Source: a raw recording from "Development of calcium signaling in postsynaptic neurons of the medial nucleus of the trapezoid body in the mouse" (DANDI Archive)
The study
The medial nucleus of the trapezoid body (MNTB) is an auditory brainstem relay of glycinergic neurons, each driven by a giant glutamatergic synapse, the calyx of Held. The authors image calcium in brainstem slices from mice aged one day to three weeks, spanning hearing onset at about day 12, while giving receptor agonists or trains of electrical stimuli.

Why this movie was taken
It is one recording of many, made to compare receptor-linked calcium signals across ages; it was not chosen for what it shows. MNTB in a slice from a male mouse, postnatal day 14; AMPA, an agonist of AMPA-type glutamate receptors, is applied, but its time and dose are not stored. Widefield GCaMP fluorescence (brighter when calcium rises), 199 frames about 3 s apart, 0 to 595 s, pixels binned 4x4. Left: fluorescence at one fixed contrast, not bleach-corrected. Right: dF/F against the first 40 s, smoothed, background not subtracted, roughly bleach-corrected using the last 40 s; black -6.6%, dark grey no change, white +19.7%. Motion is not corrected: paired light and dark edges suggest movement, slow darkening may be bleaching, and bands or uniform shifts may be optical. Scale not recorded; the picture may be rotated or mirrored.

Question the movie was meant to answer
Does calcium in MNTB cells change when AMPA is applied at this age, and if so in which cells, when and for how long?

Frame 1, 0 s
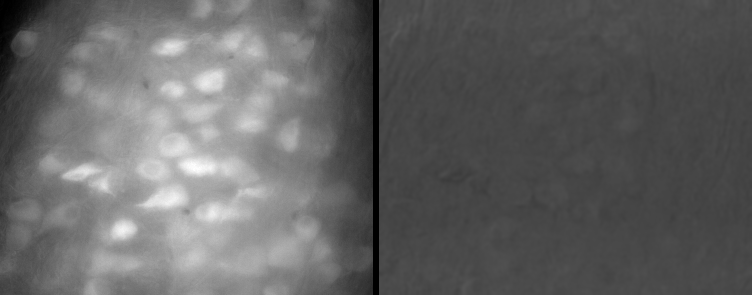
The principal neurons of the MNTB are resting here, two days past hearing onset. Each normally receives one calyx of Held from the opposite cochlear nucleus; glutamate from the calyx opens somatic AMPA receptors, and the neuron fires precisely timed spikes that send glycinergic inhibition to neighbouring auditory nuclei. Applied AMPA bypasses the calyx and tests the postsynaptic side. Calcium could enter through the AMPA receptors themselves, which in other work at this synapse contain little GluA2 and so pass calcium (PMC6961283), or through voltage-gated channels opened by depolarization, while pumps, exchangers and buffers work to clear it. Maturing MNTB neurons also exchange slow GluA1 for fast GluA4 receptors (PMC6961283) and are thought to gain strong potassium currents that limit depolarization, so a P14 response may be smaller or briefer than in a neonate.

Dozens of rounded or tapering somata express GCaMP, packed between dimmer, streaked flanks that are probably fibre-rich. Some cells have a dimmer centre, consistent with a nucleus that excludes the sensor; others are bright throughout, which could mean higher expression, nuclear sensor, elevated resting calcium or poorer health. Brightness alone therefore cannot rank their calcium. The dF/F map is nearly uniform, with no soma standing out, so no cell shows a calcium transient at this moment. The diffuse glow includes out-of-focus cells, which will dilute any somatic change.

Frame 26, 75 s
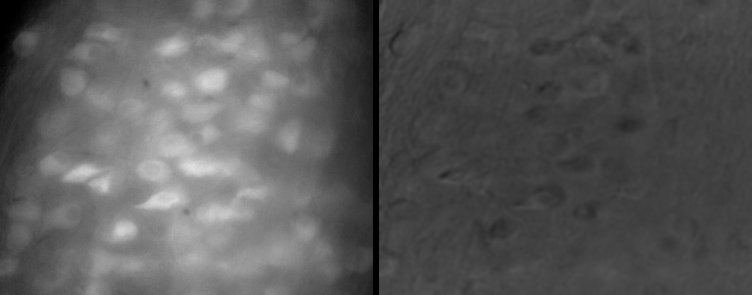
The MNTB neurons still show no calcium rise. Instead, a scattered subset of somata falls slightly below baseline, faintly by about 36 s and more clearly through 75 s, while their neighbours stay near zero. A slow, lasting dip of only 1 to 2% is not what AMPA receptor opening should produce, since depolarization would admit calcium and brighten the sensor.

Tissue movement, mostly in depth, probably explains much of it. A rounded cell near one flank and a ring-shaped soma in the middle become more sharply outlined, while several somata on the opposite side blur. Paired light and dark edges also trace cell borders and flanking fibres. The slice may be settling or swelling slightly, perhaps as the perfusion changes, but nothing here identifies the cause. Faster sensor bleaching in some somata, or a small real fall in resting calcium, remains possible. Either AMPA has not reached these cells yet, or any response is too small to see through this drift.

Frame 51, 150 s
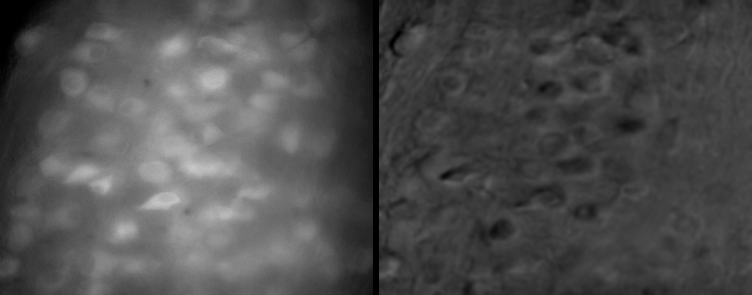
The MNTB neurons still show no calcium rise; no soma or group of somata brightens as a whole. The same somata that were dipping at 75 s go on dipping, the darkest now several percent below baseline. The change is gradual to 126 s. At 129 s the whole field, including the nearly cell-free flanks, drops by about 1.4% in a single frame, sinks slightly to about 144 s and partly recovers by 150 s. A step this even, shared by tissue with few somata, is more likely optical than neuronal, and it accounts for roughly half of the somata's later darkening.

The tissue is evidently still moving through the focal plane. The ring-shaped soma in the middle, sharp at 75 s, loses its dim centre and looks filled, while the tapering soma beside it gains a crisp rim around a dimmer interior, probably its nucleus. This strengthens the movement explanation, although bleaching or a small calcium fall could add to it. Slight swelling, from AMPA or otherwise, could move the cells, but nothing here tests that. A weak AMPA response could be hidden by this drift; a large one is not present.

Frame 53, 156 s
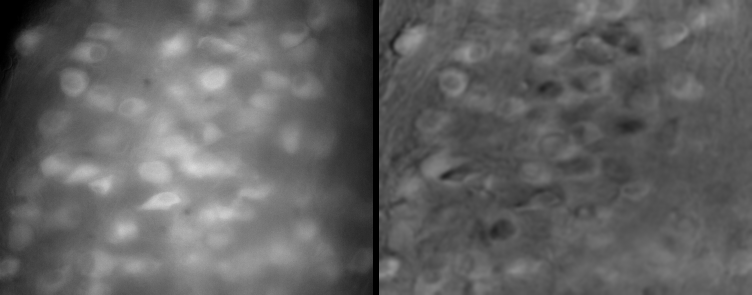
The MNTB neurons now begin a calcium rise, probably because AMPA has reached them. By 153 s a few somata brighten, mainly toward one flank and one end of the nucleus; by 156 s these are brighter and others have joined, including a cell near the opposite flank. They brighten as whole cell bodies in place, within two frames, unlike the slow drift before. In several, the cytoplasm brightens as a ring around a dimmer centre, as expected if the nucleus excludes most of the sensor.

AMPA receptor current is probably depolarizing these cells and opening voltage-gated calcium channels; direct entry through GluA2-lacking receptors could contribute. The movie cannot separate the two.

Many central somata remain below baseline, but their earlier dip may mask a rise, so they are not clearly non-responders. The tissue between somata also lifts, which could be out-of-focus cells responding, neuropil or an optical shift. Uneven onset may reflect drug access or differing sensitivity.

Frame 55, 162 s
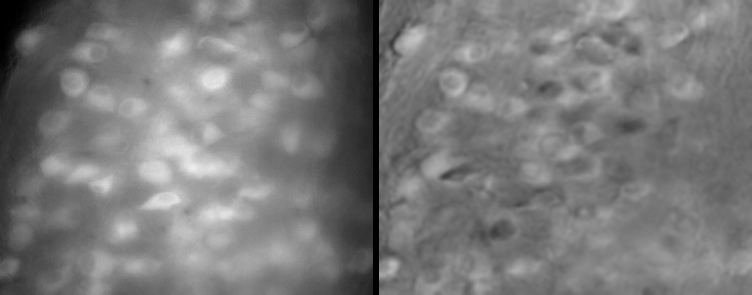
The calcium signal is now spreading from the first scattered somata into much of the nucleus. Between 156 and 162 s, several central neurons brighten, some only along one edge of the soma, by about 4 to 5% of baseline. The earliest responders, such as the ring-shaped cell near the flank, gain about as much and keep their contrast with the surrounding tissue. Calcium entry therefore still outpaces clearance in early and late cells alike, with no plateau yet.

The tissue between somata rises nearly as much as many cells do. Responding neurons above and below focus, together with dendrites, could produce this if AMPA is penetrating the slice. The fibre-rich flanks also brighten, so scattered light or an optical contribution is likely. Their rise is only about half as large, and weakest on the side opposite the early responders, which argues against a purely uniform light change.

The formerly dipping somata lift by about 3 to 4% with their surroundings but stay darker than them. They may be responding weakly, or borrowing out-of-focus light, with defocus still masking their own signal.

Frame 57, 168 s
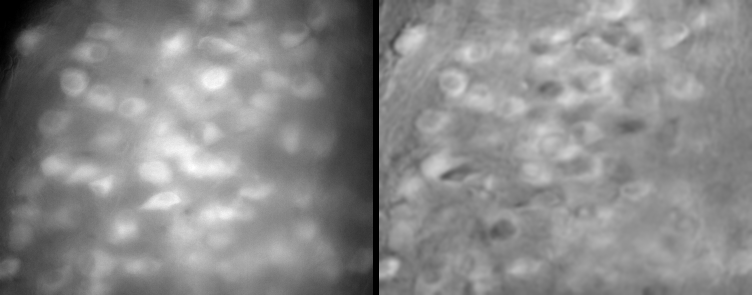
The calcium rise is still building across the MNTB. From 162 to 168 s the central somata gain about 3.5 to 4 more points of dF/F, and the earliest responders near the flank are not yet steady: they gain about 3 points, slightly less than the centre and slightly more than the fibre-rich flanks. Cell outlines barely change, so new focal movement is unlikely to explain this rise. Sustained AMPA receptor current is probably keeping calcium entry ahead of clearance in both groups, with the early cells beginning to slow.

Much of the increase is shared between somata. Dendrites and out-of-focus neurons could contribute, but the cell-poor flanks also lift by about 2 points. Both ends of the field dim at 165 s before recovering, a band too regular to be a cellular response. The formerly dipping somata lighten with their surroundings and still show no clear response of their own. The bright interior and dark rim of the central ring-shaped soma probably reflect its earlier focus change, not nuclear calcium.

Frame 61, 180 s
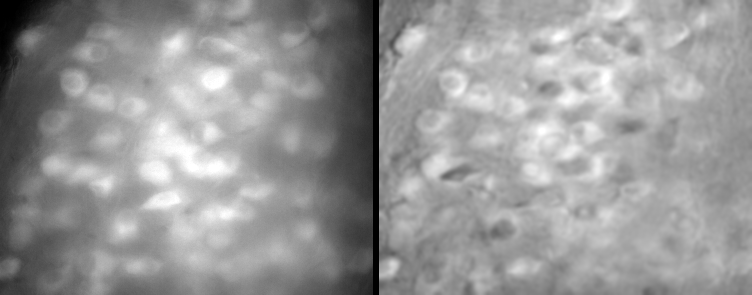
Calcium in the central MNTB neurons is still climbing, now about 25 s after the first cells responded, so entry probably continues to outpace clearance there. Between 168 and 180 s, bright patches beside and between the central somata gain about 4 to 5 points of dF/F, and a blurred soma between the centre and the early-responding flank begins to stand out. The early ring-shaped responders gain only 2 to 3 points, little more than the cell-poor flanks, so their own rise is now levelling off.

A well-resolved soma farther toward the opposite flank slows in the same way, and the centre's lead over both flanks keeps widening, so the growing centre is harder to explain by a uniform light change. A brief lift at both ends of the field at 174 s, mostly gone by 177 s, is probably optical. The gain is blurred and crosses cell borders, which suggests that out-of-focus neurons and dendrites contribute. Slower AMPA penetration to deeper cells could explain the delay, but that is a guess.

The formerly dipping somata rise by about 2 points and remain darker than their surroundings, so their own response is still unresolved.

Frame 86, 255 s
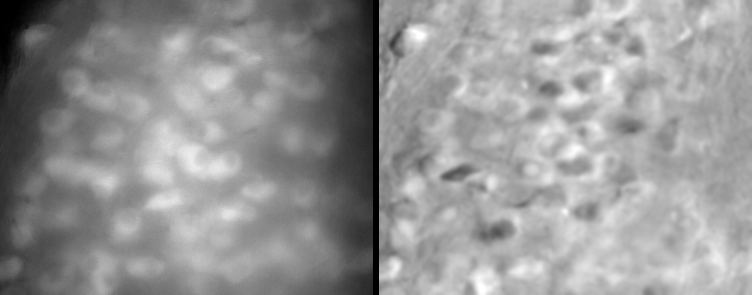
Calcium in the MNTB neurons has passed its peak, but only part of the rise has gone. The early responders near the flank turn over first, near 180 s, and the central cells near 195 s. At 255 s the centre still sits about 13% above baseline, against about 14% at its peak, and keeps roughly 70% of its excess over the fibre-rich flanks. Calcium entry has therefore probably slowed rather than stopped. Receptor desensitization or the start of AMPA washout could reduce entry, letting pumps and exchangers gain ground; the movie cannot separate these.

The early ring-shaped responders lose most of their contrast with their surroundings, but that tissue is itself still raised and the cells' rims are blurring, so defocus exaggerates their fall. A field-wide drop at 213 s that includes the flanks is probably optical. A soma at one end of the nucleus gains on its neighbours, clearly so after about 204 s, and a thin, branching structure near the opposite flank sharpens. Both could be coming into focus; a late calcium rise in that soma remains possible. The bright cell at the flank's edge is losing contrast and has a dark border, so displacement may sustain part of its signal.

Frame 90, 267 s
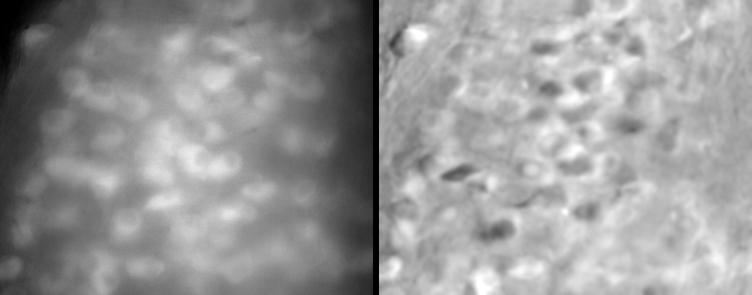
The MNTB neurons show no new calcium event over these 12 s, and they are not back at rest. The somata, the tissue between them and the fibre-rich flanks all stay near the raised level reached after the peak, and the centre keeps its lead over the flanks. Calcium entry and removal are probably close to balance at an elevated level, as would be expected if some AMPA still acts.

The corrected signal creeps up by about 0.7 points everywhere, flanks included, while raw fluorescence is flat. That fits a bleach correction removing slightly too much, or slowly changing light, better than renewed calcium entry.

The rest is a fixed pattern. The formerly dipping somata stay darker than their neighbours, the bright soma at one end of the nucleus and the flank cell with the dark border hold their signal, and the thin branching structure keeps its outline. Stable pairs of light and dark edges suggest that much of this contrast reflects tissue that has shifted, rather than calcium held high in some cells and low in others. A sustained rise in the bright end soma is still possible.

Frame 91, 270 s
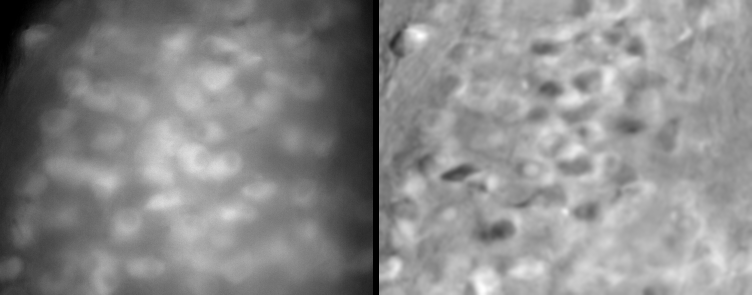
The MNTB neurons show no cell-specific calcium change in these three seconds. The whole field, including somata, the brighter patches beside them, the tissue between and the cell-poor flanks, loses about 2% in one frame. Calcium clearance would be expected to lower the signal most in the neurons that had responded, at rates that differ between cells. A step this even is more likely a change in excitation or collected light, like the earlier shared drop, although a little continued clearance could be hidden in it.

Every soma keeps its outline, and the ring-shaped cell keeps its bright interior and dark rim, so the tissue has not moved noticeably through focus. The neurons remain well above their starting level, about 10% across the field even after the step, so the calcium response is still in progress and there is no sign of a second one.

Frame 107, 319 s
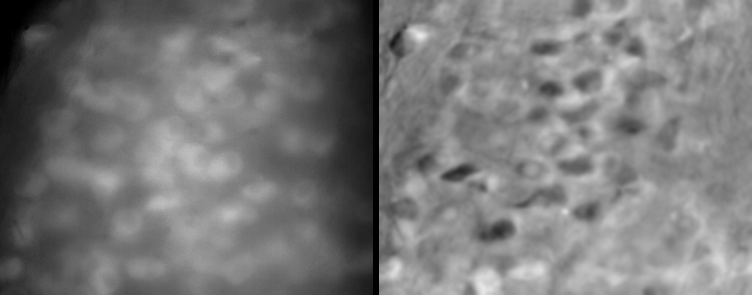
The MNTB neurons are now clearing calcium slowly, so the balance I inferred at 255 to 267 s has tipped toward removal. Through 319 s the signal falls gradually, by about 3 points of dF/F in the responding somata and the central patches but only about 1.6 in the fibre-rich flanks. Averaged over areas larger than a cell, the regions that rose most at the start of the response now lose most. A shared light change or loss of focus would not easily reproduce that map, although residual bleaching may add to the fall.

Pumps and exchangers are probably removing what entered during AMPA exposure as receptor drive wanes. The formerly dipping somata fall about as much as the clear responders. They had lifted by 8 to 14% with their surroundings, so they could be losing calcium of their own, out-of-focus glow from recovering neighbours, or focus. Cells continue to blur slightly, which exaggerates the fall of the sharpest ones. The field remains about 8% above baseline, so the response is not over.

The bright soma at one end of the nucleus stays bright, and no cell shows a second rise.

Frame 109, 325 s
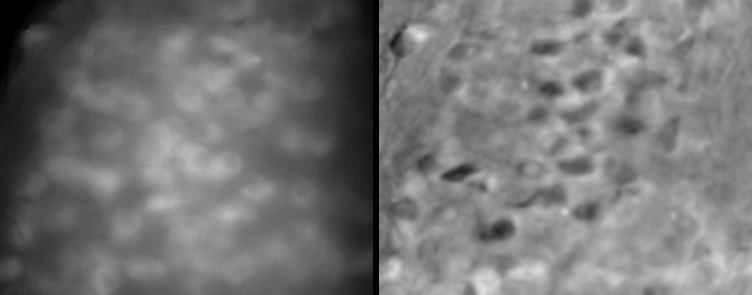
The MNTB neurons show no distinct calcium event in these six seconds. Tissue toward the flank with the thin branching structure dims very slightly by 325 s, but the cells there and the material between them fall together, and no soma changes on its own. A loss this small and shared is within the range of the earlier brief optical shifts, so it neither supports nor weakens the idea of a slow tail of calcium clearance.

The dark somata, the ring-shaped cell and the branching structure all keep their outlines, so the tissue is holding its position. The bright soma at one end of the nucleus also stays bright. Its persistence still fits a lasting change of focus, although calcium held high in that one cell cannot be excluded. If AMPA is still present, it is not driving a new rise large enough to see here.

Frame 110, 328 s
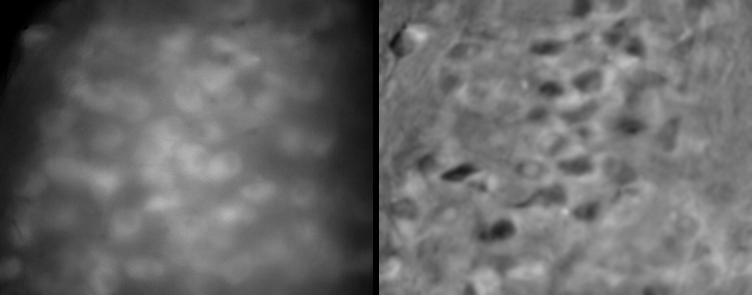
The MNTB neurons show no calcium event of their own in these three seconds. The whole field dims by about 1%, and by about 3% in bands at its two ends, with somata, the tissue between them and the almost cell-free flanks all affected. Calcium clearance should act mainly in neurons that still hold extra calcium, so a loss shared with cell-poor tissue within one frame is more likely optical. A small amount of clearance could be hidden beneath it.

The somata keep their shapes and blur, and the dark cells keep their contrast with their neighbours, so there is no sign of fresh movement through focus. This step says little about the slow calcium recovery seen through 319 s. It does show that shared light changes can account for part of the decline, and there is still no second rise to suggest renewed AMPA receptor drive.

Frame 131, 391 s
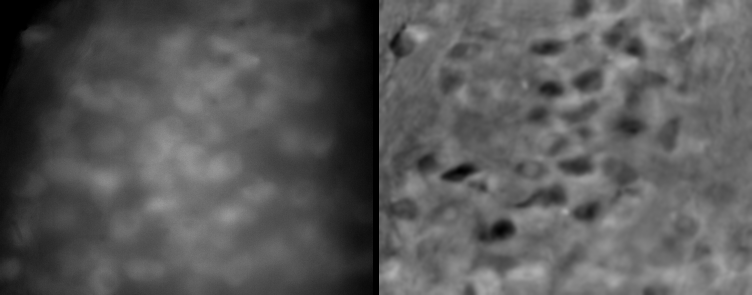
The MNTB neurons go on recovering over this minute, with no second calcium rise. Raw fluorescence falls at about 5% per minute, nearly three times its rate before the response. Bleaching under steady light should slow with time, not speed up, so continued calcium clearance, a further loss of light, or both must contribute. The central cells and patches lose about 3 points of dF/F while the fibre-rich flanks lose under 2, which favours real clearance by pumps and exchangers. By 391 s the centre keeps only about a quarter of its peak excess over the flanks.

Bleaching is probably part of it too: in this stretch the loss follows each region's original brightness more closely than the size of its earlier rise. The already dark somata deepen along with their neighbours and still cannot be read separately. Blur increases only slightly, so fresh movement through focus is not the main cause.

The bright soma at one end of the nucleus fades with its surroundings but still stands out, more like a lasting focus change than an independent calcium event.

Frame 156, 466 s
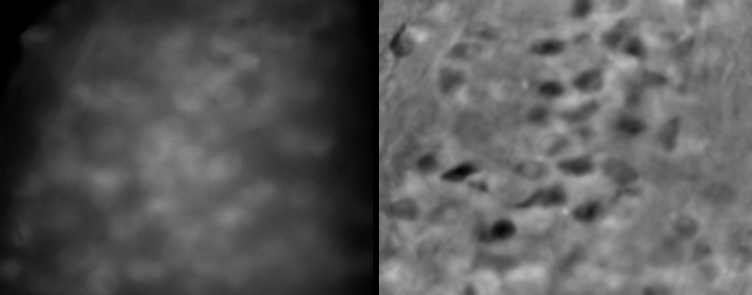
The MNTB neurons show no second calcium rise, and the slow recovery seen to 391 s has levelled off by about 400 to 412 s. The centre's remaining lead over the flanks hardly changes afterwards, so the AMPA-linked part of the signal has mostly gone and what remains is too small to separate from drift.

Between 436 and 454 s the corrected signal climbs by about 2.5 points, then loses more than half of that by 463 s. The cell-poor flanks climb almost as much as the somata, and raw fluorescence itself rises by about 1.5%, so an overcorrected bleach estimate cannot explain it. A temporary increase in excitation or collected light is likelier than calcium entering every part of the tissue together. A small calcium change could be hidden here, but no soma rises distinctly on its own.

The dark somata keep their places and shapes, and the bright cell at one end still stands out. A slightly clearer dark soma near the early-responding flank suggests only minor further focus drift. Any AMPA still present is not driving a detectable new response.

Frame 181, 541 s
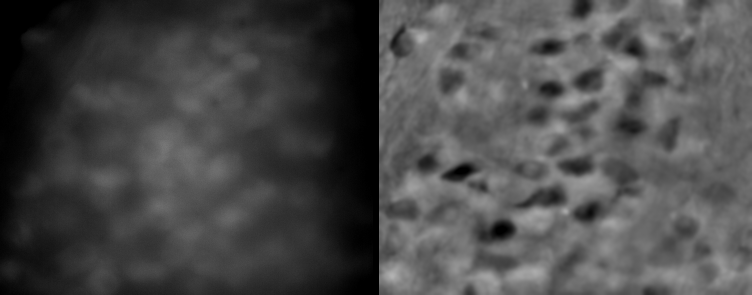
The MNTB neurons show no second calcium rise over these 75 s, and no soma changes apart from its neighbours. Corrected fluorescence holds nearly level, then slips slightly toward 541 s in somata, the tissue between them and the fibre-rich flank alike. The small lift seen before 466 s has therefore not lasted, which weakens the idea that it was a calcium event. Raw fluorescence keeps fading across the whole nucleus, as expected from sensor bleaching, although a change in light or collection could add to it.

The dark somata, the ring-shaped cell and the thin branching structure keep their shapes and places, so their contrast now looks like a lasting record of the earlier tissue shift rather than ongoing calcium handling. The only likely AMPA response remains the rise that began near 153 s and declined gradually until about 400 s. Whether calcium returned fully to rest cannot be judged, because the bleach correction is itself set from the end of the recording.

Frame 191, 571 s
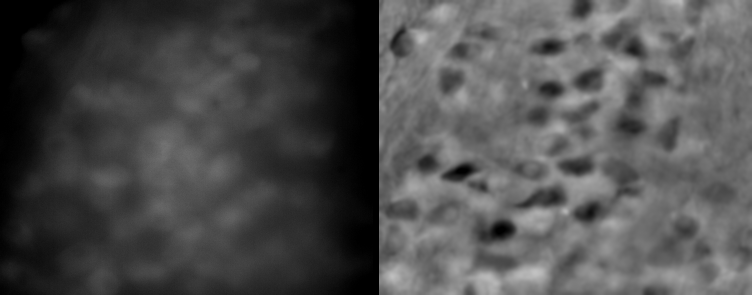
The MNTB neurons show no calcium event over these 30 s. Fluorescence in the somata, the tissue between them and the fibre-rich flank drifts up and down together by about as much as neighbouring frames differ, ending slightly lighter at 571 s. The small slip noted at 541 s has therefore not continued and was probably the same shared, optical fluctuation rather than falling calcium.

The dark somata, the ring-shaped cell and the bright soma at one end of the nucleus keep their outlines and their contrast with their neighbours, so the tissue is still and no single cell is loading or clearing calcium detectably. Any AMPA receptor drive that remains is too weak, or too well matched by clearance, to register here. Brief spike-related transients could still pass unseen at one frame every 3 s. The flat level does not prove a return to rest, because the bleach correction draws on this same period.

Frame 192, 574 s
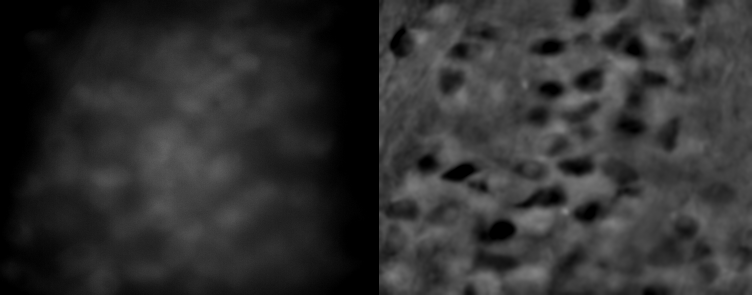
The MNTB neurons show no calcium event of their own here; the whole field, cells and fibres alike, loses fluorescence within a single 3 s frame. The dark somata, the brighter patches between them, the bright soma at one end of the nucleus and the cell-poor flanks all drop together by several percent, and the raw signal falls too. Calcium clearance could hardly do this: it would be graded, differ between cells and spare tissue with few somata. A drop in excitation light or collected light is far more likely, larger than the shared dips seen earlier.

The somata keep their outlines and their contrast with their surroundings, so neither a focus shift nor sudden swelling or loss of cells explains it. The step also falls inside the last 40 s used to set the bleach correction. If it lasts, it could have biased that correction, making the slow trends after the AMPA response even less reliable as a measure of resting calcium.

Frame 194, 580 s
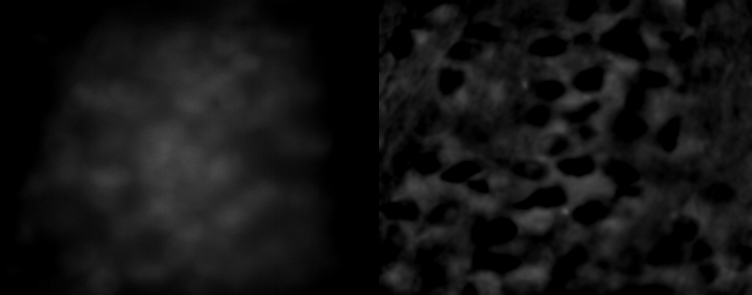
The MNTB neurons show no calcium event of their own here; the recording takes a second field-wide loss of fluorescence. Signal holds steady from 574 to 577 s, then by 580 s the somata, the tissue between them and the fibre-rich flank all drop by several percent, and the raw signal dims too. A fall in calcium shared equally by cells and cell-poor tissue within one frame is unlikely. Two steps separated by a steady frame fit excitation or collected light falling in stages.

The dark somata seem to enlarge and merge, but this is not swelling: their dimmer margins have passed below the display's lower limit, while the raw outlines and cell positions hold. The brighter patches beside the central somata still stand out, so the pattern left by the earlier tissue shift persists. Any small calcium change now would be hidden, and these late steps further weaken the bleach correction as a guide to whether the neurons returned to rest.

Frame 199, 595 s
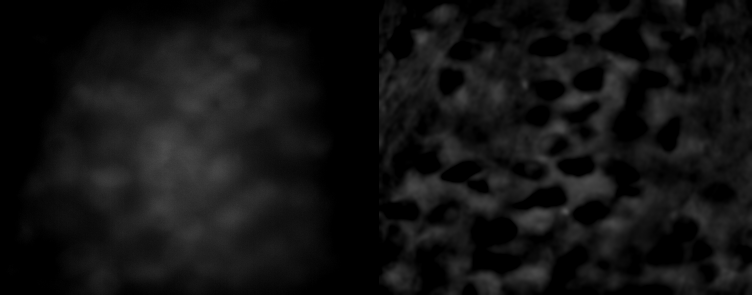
The MNTB neurons end the recording without a second calcium rise. Somata and the tissue between them stay near the low level reached at 580 s. A brief lift at 592 s, strongest along opposite edges of the field and shared by cells and cell-poor tissue, is mostly gone by 595 s, so it is optical flicker rather than a calcium transient. Cell outlines hold, and the lack of recovery fits a lasting loss of excitation or collected light, leaving the final level uninformative about resting calcium.

For the question asked, the best evidence of an AMPA response remains the rise that began in scattered somata near 153 s, spread through the centre, peaked near 180 to 195 s and declined slowly until about 400 s. Its abrupt, cell-shaped onset is hard to blame on bleach correction; the exact length of its tail is less certain. The persistently dark somata remain unresolved, not proven non-responders, because focus drift preceded the rise. The route of calcium entry, and whether calcium returned fully to rest, also remain open.

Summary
MNTB principal neurons normally receive glutamate from a calyx of Held. Applied AMPA bypasses the calyx; calcium can then enter through voltage-gated channels or through the GluA2-poor receptors reported at this synapse (PMC6961283), and is cleared by pumps, exchangers and buffers. The neurons showed no calcium rise through 150 s, while tissue shifted through focus and some somata fell slightly below baseline. At 153-156 s scattered somata brightened, mostly near one flank. The signal spread to central cells and the tissue between them by 162-168 s. Early responders peaked near 180 s and the centre near 195 s, about 14% above baseline. Only part of this had gone by 255-267 s. The signal then sank gradually to about 400 s, most where the rise had been largest up to 319 s, which fits slow calcium clearance, with bleaching and light changes adding to the fall. No second rise followed. Field-wide losses at 574 and 580 s were probably optical, so the final level says little about resting calcium.

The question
Partly. Calcium probably rose in MNTB neurons, beginning in scattered somata at 153-156 s, spreading by 162-168 s and peaking at 180-195 s. The centre's excess over the cell-poor flanks fell to half near 320 s and was mostly gone by about 400 s: roughly four minutes in all. The rapid, cell-shaped onset is the strongest evidence. Two other P14 AMPA recordings also show cell-shaped rises, from about 168-186 s, that outlast their peak by minutes; an NMDA recording at P21 shows no such abrupt rise. However, focus drifted throughout, ring-shaped responders blurred at 0 s are sharp at 168 s, and shared brightening includes cell-poor tissue. Responders therefore cannot be counted reliably, nor dark somata called non-responders. AMPA timing is unknown and no vehicle or blocker control was seen, so causation, latency and amplitude remain unsettled. Light steps and an end-weighted bleach correction leave the tail's length approximate and return to rest unjudged.

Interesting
1. Many persistently dark somata were among the brightest, sharpest cells at 0 s. They lifted by 8-14% during the response, but less than the tissue around them. Defocus and bleaching are the likeliest reasons; high initial calcium that later fell is possible. Confidence in the pattern is moderate, in a calcium cause low. Test with a ratiometric or lifetime sensor and volumetric imaging.

2. The tissue shifted before the response and kept losing sharpness to the end; somata were widely blurred by 319 s. AMPA-evoked swelling could contribute to the later blur, but drift or perfusion could do the same. Confidence in movement is high, in swelling low. Test with vehicle and AMPA-receptor blocker controls, a calcium-insensitive volume marker and z-stacks.

3. Scattered somata near one flank led, reaching half their rise about 3-15 s before the central cells and peaking roughly 10-15 s earlier. This could reflect drug access, depth or differing receptor and potassium currents. Confidence in the staggered timing is moderate, in any cell difference low. Test with local AMPA puffs and a dye tracking delivery, then recordings from early and late cells.

